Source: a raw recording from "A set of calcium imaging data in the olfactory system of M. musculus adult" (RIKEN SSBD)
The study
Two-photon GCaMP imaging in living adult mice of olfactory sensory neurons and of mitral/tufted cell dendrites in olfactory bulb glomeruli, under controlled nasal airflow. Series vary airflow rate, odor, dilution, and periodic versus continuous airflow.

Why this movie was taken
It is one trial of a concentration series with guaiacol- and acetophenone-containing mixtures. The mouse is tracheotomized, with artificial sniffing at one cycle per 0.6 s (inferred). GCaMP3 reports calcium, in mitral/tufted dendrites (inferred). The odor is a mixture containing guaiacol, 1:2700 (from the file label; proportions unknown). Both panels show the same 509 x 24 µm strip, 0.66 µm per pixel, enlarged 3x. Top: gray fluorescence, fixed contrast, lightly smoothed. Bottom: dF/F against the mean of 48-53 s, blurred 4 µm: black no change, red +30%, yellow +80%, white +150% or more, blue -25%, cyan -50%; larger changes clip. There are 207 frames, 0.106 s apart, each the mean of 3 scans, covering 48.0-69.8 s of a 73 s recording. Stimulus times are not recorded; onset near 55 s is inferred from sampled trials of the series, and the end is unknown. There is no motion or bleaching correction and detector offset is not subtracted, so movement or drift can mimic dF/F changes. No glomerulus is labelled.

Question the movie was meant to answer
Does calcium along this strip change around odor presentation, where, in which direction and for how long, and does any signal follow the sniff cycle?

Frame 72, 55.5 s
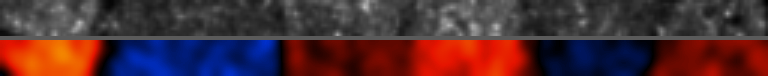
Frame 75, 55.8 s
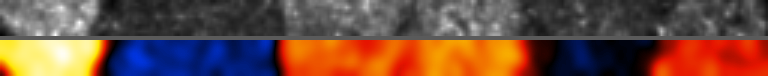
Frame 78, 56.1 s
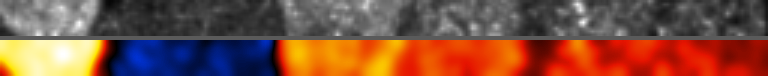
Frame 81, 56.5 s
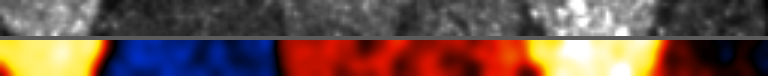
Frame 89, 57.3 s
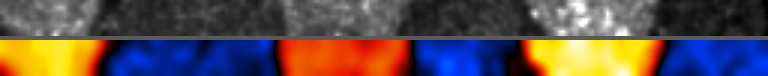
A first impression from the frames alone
About one second of excitation is followed by almost 13 s of rhythmless suppression, lasting to the end of the movie. Frames: the strong group rises to about 55% by 55.8 s, crosses zero at 56.9 s, deepens to about 30-33% low and shows no sniff rhythm to 69.8 s, although every other group regains one. It had the largest airflow swings before odor. Established: suppressed tuft calcium mostly accompanies reduced glutamate in other work [PMC8059884]. Inference: lasting presynaptic or periglomerular inhibition, or sensory axons silenced by deep adaptation or depolarization block, which would remove the airflow response too. The summary's report that it also goes flat in two other trials makes a chance focus shift less likely.

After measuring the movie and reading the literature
Brief odor burst, then one glomerulus goes silent
In one mouse, in three of three odor trials, one patch of the smell center responds for one to two seconds and then drops to a low level that no longer follows the sniffs, still so about 8 seconds after the odor seems to have ended, when the five neighboring patches follow them again; the cause is untested.

The tests that would settle the cause (axonal imaging, blockers, blank air, a z-stack) are not in this dataset excerpt. What follows establishes a pattern in one patch of one mouse, in three of three trials.

Before odor, all six glomerulus-like patches pulse with the artificial sniff, once per 0.602 s, as expected from the airflow sensitivity of sensory neurons. At odor onset patch D rises, peaks at 55.83 s and crosses its baseline at 56.89 s in the guaiacol trial, and at 57.31 s in both acetophenone trials. Its rhythm, 19-22% of baseline, then vanishes: 0.1-0.7% in the last four seconds, and an added rhythm of 2% would have been detected in every trial. The five other patches pulse at the end in all three trials. C's response falls at 61.3-61.4 s, probably marking odor offset, so D's silence outlasts odor by at least about 8 s. The movie's cut, not recovery, sets that limit.

Frame averaging, blur and baseline choice cannot remove a rhythm from one patch and leave it next door. No pixel is clipped. D's late texture differs somewhat from its pre-odor texture (r 0.76-0.80), so a local axial change is not strictly excluded, but the silent image recurs between trials as faithfully as the pre-odor image does.

The first reader needs two corrections. F, not D, had the largest airflow swings. And A, C and F reach similar rhythmless floors in the guaiacol trial and recover; D is the extreme of a shared behaviour.

On cause, network-wide inhibition is unlikely, because neighbors recover. Scaled to overall brightness, D's floor is 0.341-0.356 in all trials although the bursts differ twofold, which suggests near-zero activity and argues against burst-dependent after-effects. I favor failure of D's sensory input by depolarization block or deep adaptation (about 50%). Against it, D sinks slowly for some 5 s while already rhythmless, which suits a building inhibition within its glomerulus (about 28%). Lingering odor, which could prolong a block, has mixed support: the rhythm after odor is enhanced in A in three of three trials, F in two, C in none.

The nearest paper opened, PMC8059884, finds that suppressed tufts mostly lack glutamate but scores suppression only until 0.5 s after odor. Sodium-channel inactivation by prolonged receptor current is described in PMC8092659 and PMC6045664. The selective, lasting loss of the airflow rhythm is what remains new, provided that the unread source paper, whose Figures 6 and S6 may plot these trials, does not report it. Axonal imaging of D would decide: flat axons would mean input failure; rhythmic axons would mean inhibition downstream.

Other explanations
1. Lasting inhibition inside D's glomerulus (presynaptic GABA-B/D2, periglomerular): about 28%. For: can be glomerulus-specific; the slow deepening over 57.5-62 s suits a building inhibition. Against: no clear decay over the last 4-7 s, longer than GABA-B effects usually last (established knowledge); floor independent of burst size in 3 trials. Not excluded by any test here.

2. Antagonism or inverse agonism by lingering mixture components: about 9%. For: mixtures; antagonism is widespread in mouse sensory neurons (PMC7335155, abstract only). Against: two differently labelled mixtures act alike, though components may overlap.

3. Network-wide lateral inhibition: about 5% as sole cause. For: B falls during odor without excitation. Against: B rises by 61.1-62.4 s and A, C and F recover in 3 of 3 trials while D does not.

4. Intrinsic after-hyperpolarization or calcium clearance in mitral/tufted cells: about 5%. Against: a twofold larger burst gives no deeper scaled floor; C responds for 6 s and recovers in about 3-4 s.

5. Artefact (focus, drift, clipping, bleaching, airflow stop): about 3%. For: late texture of D is below its noise ceiling. Against: same silent image across trials, sharp border, no clipped pixels, rhythm next door.

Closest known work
NEAREST OPENED: PMC8059884 (passages). Same: mitral/tufted tuft suppression below baseline, with reduced glutamate; adaptation stronger at higher concentration. Differs: suppression scored only to 0.5 s after offset; no artificial-airflow rhythm as a probe in the passages read. What is left as new: one patch losing its airflow rhythm completely for at least about 8 s after odor while five neighbors have theirs.

PMC8092659 (passages): prolonged receptor current in NCKX4 knockouts inactivates sodium channels. Same: proposed mechanism. Differs: knockout behaviour, no glomerular imaging.

PMC6045664 (passages): Ano2 limits axonal output at high odor by sodium-channel inactivation. Differs: no lasting silence after odor in the passages read.

PMC4585128 (passages): 30 s of odor reduces later glomerular responses for minutes through peripheral adaptation. Differs: test-odor responses, longer exposure.

PMC13116878 (passages): basal glomerular activity depends on sensory spikes and airflow. Differs: no odor-induced silence in the passages read.

PMC11908152 (passages): mitral/tufted suppression grows with concentration; explained by inhibition, a lead for rival 1. Differs: scored during odor.

PMC3610170 (passages): glomerular mitral/tufted imaging; no post-odor loss of rhythm in the passages read.

PMC7335155 (abstract only): antagonism in sensory neurons.

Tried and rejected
REJECTED: clipping at black, lateral drift, bleaching, airflow stop. Largest airflow swings in D: false in 3 of 3 trials. Bigger burst, deeper suppression: scaled floors nearly equal in 3 trials.

DATA HANDLING: averaging 3 scans into 0.106-s frames samples each sniff about 5.7 times and cannot erase a rhythm in one patch while keeping it beside it. Smoothing and the dF/F blur are spatial and do not remove a patch-wide rhythm; they can mix neighbors at the edges, the likely source of the edge residue. The 48-53 s baseline affects the dF/F size, not the gray rhythm. The excerpt ends at 69.8 of 73 s, so 'to the end of the movie' is a lower bound on duration, set by the cut. The colour panel understates the fall because detector offset is kept; the gray panel may overstate it.

WENT AGAINST THE READING: slow decline to the floor and non-rhythmic residue at 58-60 s; D texture below its noise ceiling; mixed post-odor enhancement, with F below its pre-odor rhythm in the main trial and C below in all; possible slight recovery slope in trial 16; scaled floor varies a little with the scaler (0.329-0.341 by E, 0.365-0.393 by C) and the zero-activity level is not independently known.

NOT RUN (no data): blank air, z-stack, axons, glutamate, blockers, later time.

